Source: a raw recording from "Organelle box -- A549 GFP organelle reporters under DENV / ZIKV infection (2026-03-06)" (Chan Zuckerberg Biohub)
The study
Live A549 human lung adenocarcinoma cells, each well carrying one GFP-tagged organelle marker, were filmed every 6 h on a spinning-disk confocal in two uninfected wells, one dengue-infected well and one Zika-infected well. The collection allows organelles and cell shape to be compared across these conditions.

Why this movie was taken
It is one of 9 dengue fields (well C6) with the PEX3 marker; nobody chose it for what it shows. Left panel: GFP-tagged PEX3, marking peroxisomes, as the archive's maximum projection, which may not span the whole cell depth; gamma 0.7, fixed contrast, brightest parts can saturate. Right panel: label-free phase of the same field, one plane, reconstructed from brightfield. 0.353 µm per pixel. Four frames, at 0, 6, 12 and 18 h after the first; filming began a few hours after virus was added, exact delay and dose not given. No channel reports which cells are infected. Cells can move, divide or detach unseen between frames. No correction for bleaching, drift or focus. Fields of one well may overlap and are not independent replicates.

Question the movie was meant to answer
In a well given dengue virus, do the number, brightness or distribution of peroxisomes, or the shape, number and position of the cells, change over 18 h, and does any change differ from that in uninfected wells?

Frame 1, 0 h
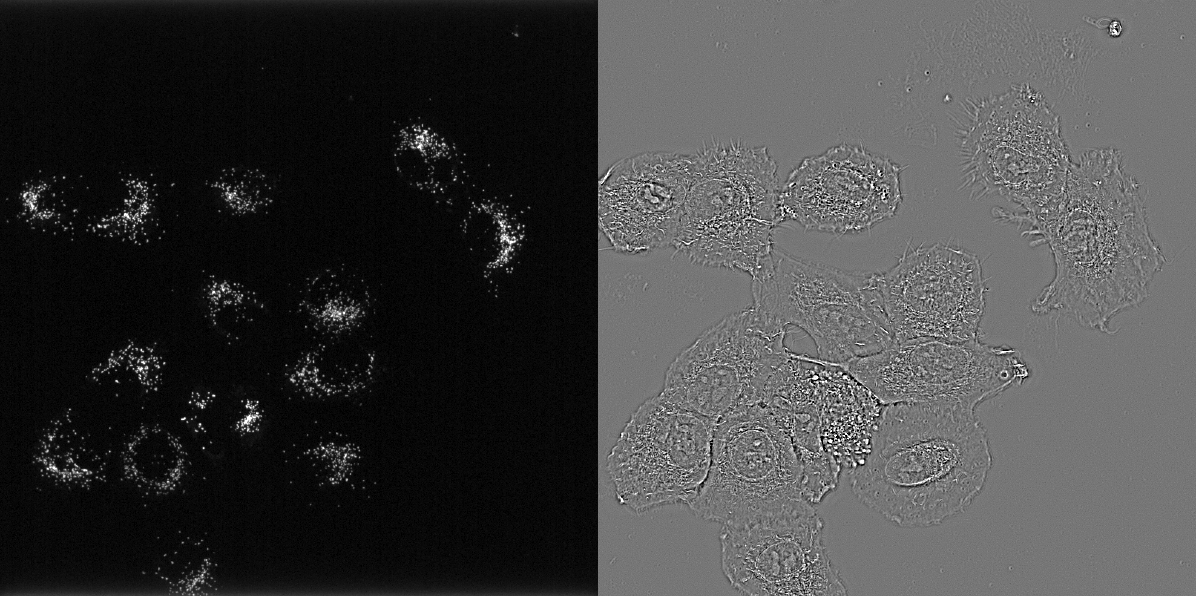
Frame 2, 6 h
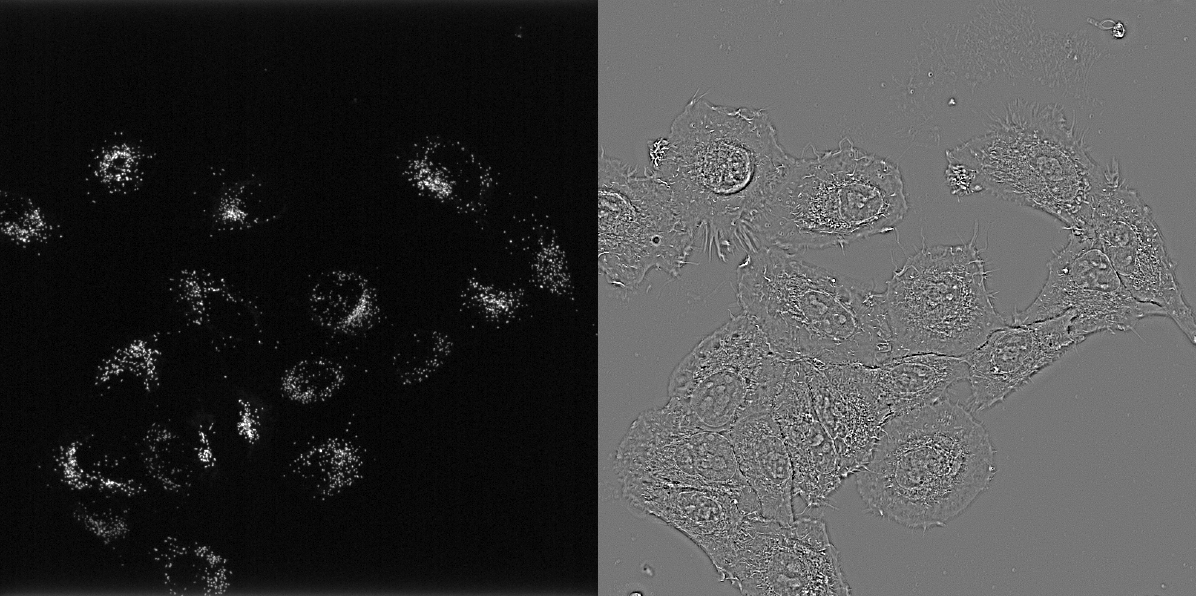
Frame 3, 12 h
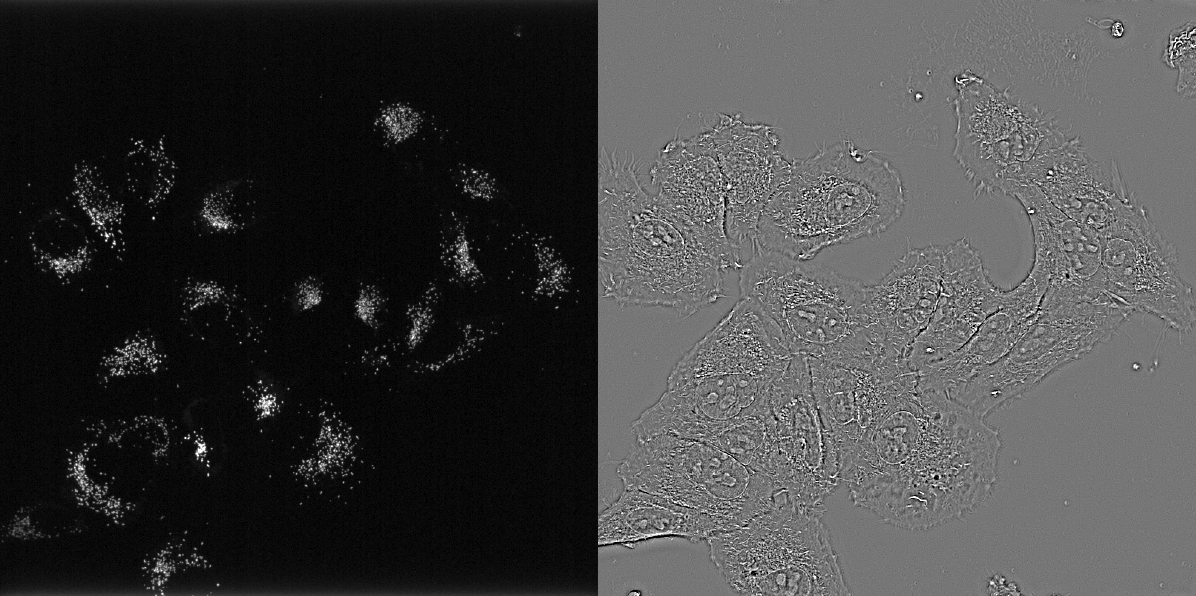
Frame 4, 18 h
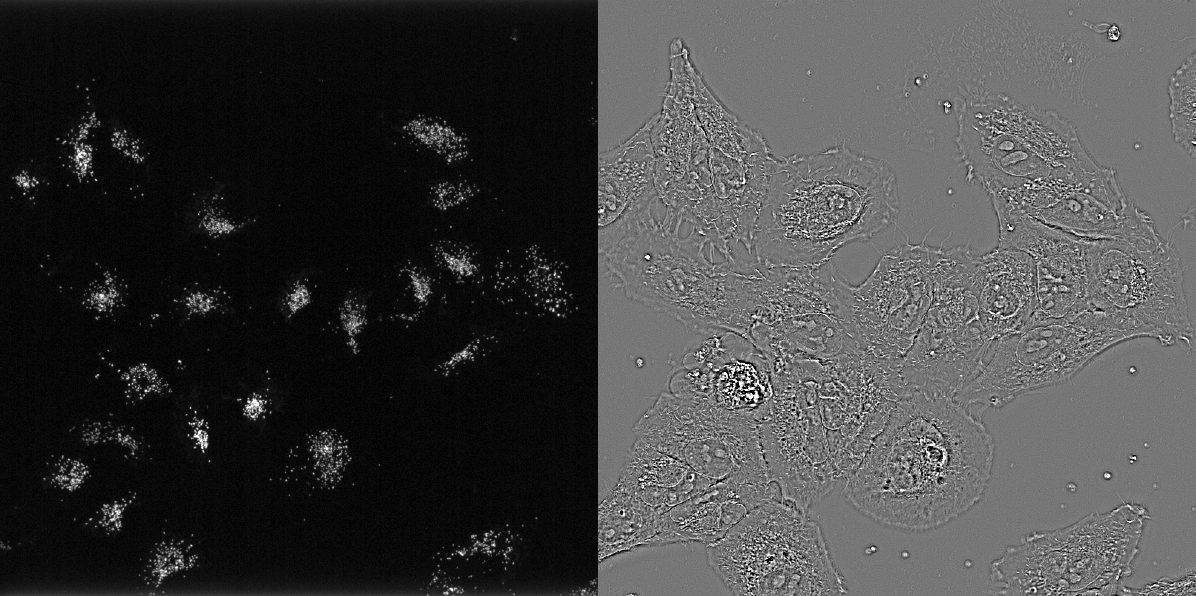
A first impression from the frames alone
Probable sister cells receive unequal peroxisome stocks, and the gap persists. Seen: three adjoining pairs differ about 2.5 to 3-fold in PEX3 signal, while three other pairs are near equal. In two unequal pairs the difference is still present 6 h later. Where pair totals match the mother, division of an existing stock is the simplest account. Known: HEK293 and HeLa cells share peroxisomes equally through the spindle poles. Inference: an off-centre crescent at cytokinesis could bias shares, creating lasting metabolic differences between sisters. Parentage is inferred from 6 h gaps.

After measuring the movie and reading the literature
A few probable sister cells differ in peroxisomes
In one field of lung cancer cells, 3 of 8 probable sister pairs (only 2 of them well supported) differed about 2.5-fold in tagged-peroxisome signal while covering similar areas, but no division was filmed, none of 7 pairs in other fields differed as much when first seen, and uneven sharing is already reported in mouse breast cells.

When a cell divides it must share out its peroxisomes. The first reader proposed that some sisters in this dengue-well field receive unequal shares. No division was filmed and no full-depth stack is available, so that cause cannot be tested here.

What is seen: 3 of 8 probable sister pairs differ 2.3-3.0-fold in PEX3 signal, A at 6 and 12 h, B and C at 12 and 18 h. The other five lie at 1.0-1.2 when uncut by the frame, apart from edge-touching H at 1.94. Capping bright pixels leaves 2.2-2.5-fold gaps, and hand-drawn footprints agree within about 15%. Pair B at 12 h is fragile: moving the segmentation seeds changes it from 0.05 to 2.43, though at 18 h it is stable.

Are they sisters? In A and C the total equals the presumed mother within 7%. None of 45 nearby control couples met both that test and the ratio, but 10 had the ratio alone and 4 passed at B's looser tolerance. So A and C are likely sisters and B is doubtful. Caution: undivided cells stay within 7% in only 8 of 18 steps, so exact matches owe something to luck.

Could the projection create it? Simulated overlap of packed puncta loses at most 36%, about 1.6-fold, too little alone. Missed depth is not excluded; dim A has weaker puncta, dim C does not.

Persistence holds for 6 h in 3 of 3 pairs, but A probably narrows to 1.47 by 18 h. In DENV_7 one pair widened from 1.47 to 2.32 and another's total grew 2.67-fold, so an unequal pair can arise after division. "Lasting metabolic differences" is unsupported: nothing metabolic was measured.

Elsewhere, 0 of 7 pairs in three movies were this unequal when first seen; four uninfected pairs began at 1.07-1.66. An apparent 4.4-fold pair failed the mother test. Dengue cannot be blamed or cleared.

With independent sorting of an assumed 100-200 peroxisomes, 2.5:1 would be very rare, which would point to clustered sharing. Crescents are seen in interphase, but no cell was caught at cytokinesis, so this mechanism is conjecture.

Published work divides: a study in HEK293 and HeLa argues for equal inheritance through spindle-pole clustering, while a 2025 mouse mammary study reports unequal total content in a subset of divisions. What remains new is a probable case in a human cancer line, 2 well-supported of 15 measured pairs, with a 6 h follow-up. Dense full-depth filming of uninfected cells would decide.

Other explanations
1. Not sisters: undivided mother beside a neighbour (about 20% for A or C, about 40% for B). B's brighter cell holds 0.92 of the mother, the sum is 1.29, and 4 of 45 control couples pass at that tolerance. Against, for B: shared cleft after a compact 6 h cell, equal footprints.
2. Equal inheritance, then unequal growth, loss or GFP expression within the gap of up to 6 h (about 20%). For: DENV_7 P1 goes 1.47 to 2.32 while its sum holds (1.06, 1.08 of mother); P2's sum reaches 2.67 of mother; an undivided main-movie cell doubles. Against: A and C already differ when first seen.
3. Projection (about 15%): missed depth could dim one cell. In A the dim cell's puncta peaks are lower (0.267 v 0.355), which fits; in C they are higher (0.452 v 0.307), which does not. In my simulation, overlap in a maximum projection removes up to 36% of signal when 200 puncta are packed from radius 40 to 15 px, at most about 1.6-fold, so overlap alone does not give 2.5-fold, but it makes sum matches approximate.
4. Unequal cytoplasm: similar footprints argue against; volume not measured.
5. Dengue effect: cannot tell; infection unmarked.

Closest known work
Nearest: PMC12033372 (opened in passages), mouse mammary epithelial cells: total peroxisomal content of the mother was asymmetrically apportioned in a subset of both luminal and basal divisions (its Supplementary Fig. 2d, not viewable). Same: unequal total content in some divisions. Differs: primary mouse cells at cytokinesis, SNAP labels, focus on peroxisome age. Left as new: a probable case in A549, a human cancer line, with the gap followed for 6 h.
PMC2633614 (opened): peroxisomes cluster at spindle poles in HEK293 and HeLa, only late in NIH3T3; argues for equal inheritance; I saw no daughter counts in the passages.
PMC6664238 (opened): review; spindle-pole association, PEX11b loss mislocalises peroxisomes (Asare 2017).
PMC5333555 (Asare 2017): not in the open collection.
PMC5888202, PMC6284566 (opened): passages mention inheritance only in passing.
PMC4046565 (abstract only): organelle abundance fluctuations.
PMC8874546 (abstract only): flavivirus capsid, PEX19 and peroxisome loss.

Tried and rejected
Puncta counts undercount crowded clusters, so totals were used. A puncta blur index was near zero in every cell and uninformative. Saturation was tested by capping and rejected as the cause. Seed jitter exposed B's 12 h segmentation as unstable. P6 in uninfected2_6 was rejected as sisters. A four-cell island in uninfected1_7 was not scored. Pairs were chosen on overlays with GFP visible, not blind, and the control couples and mothers in a check come from the same hand-placed cells.

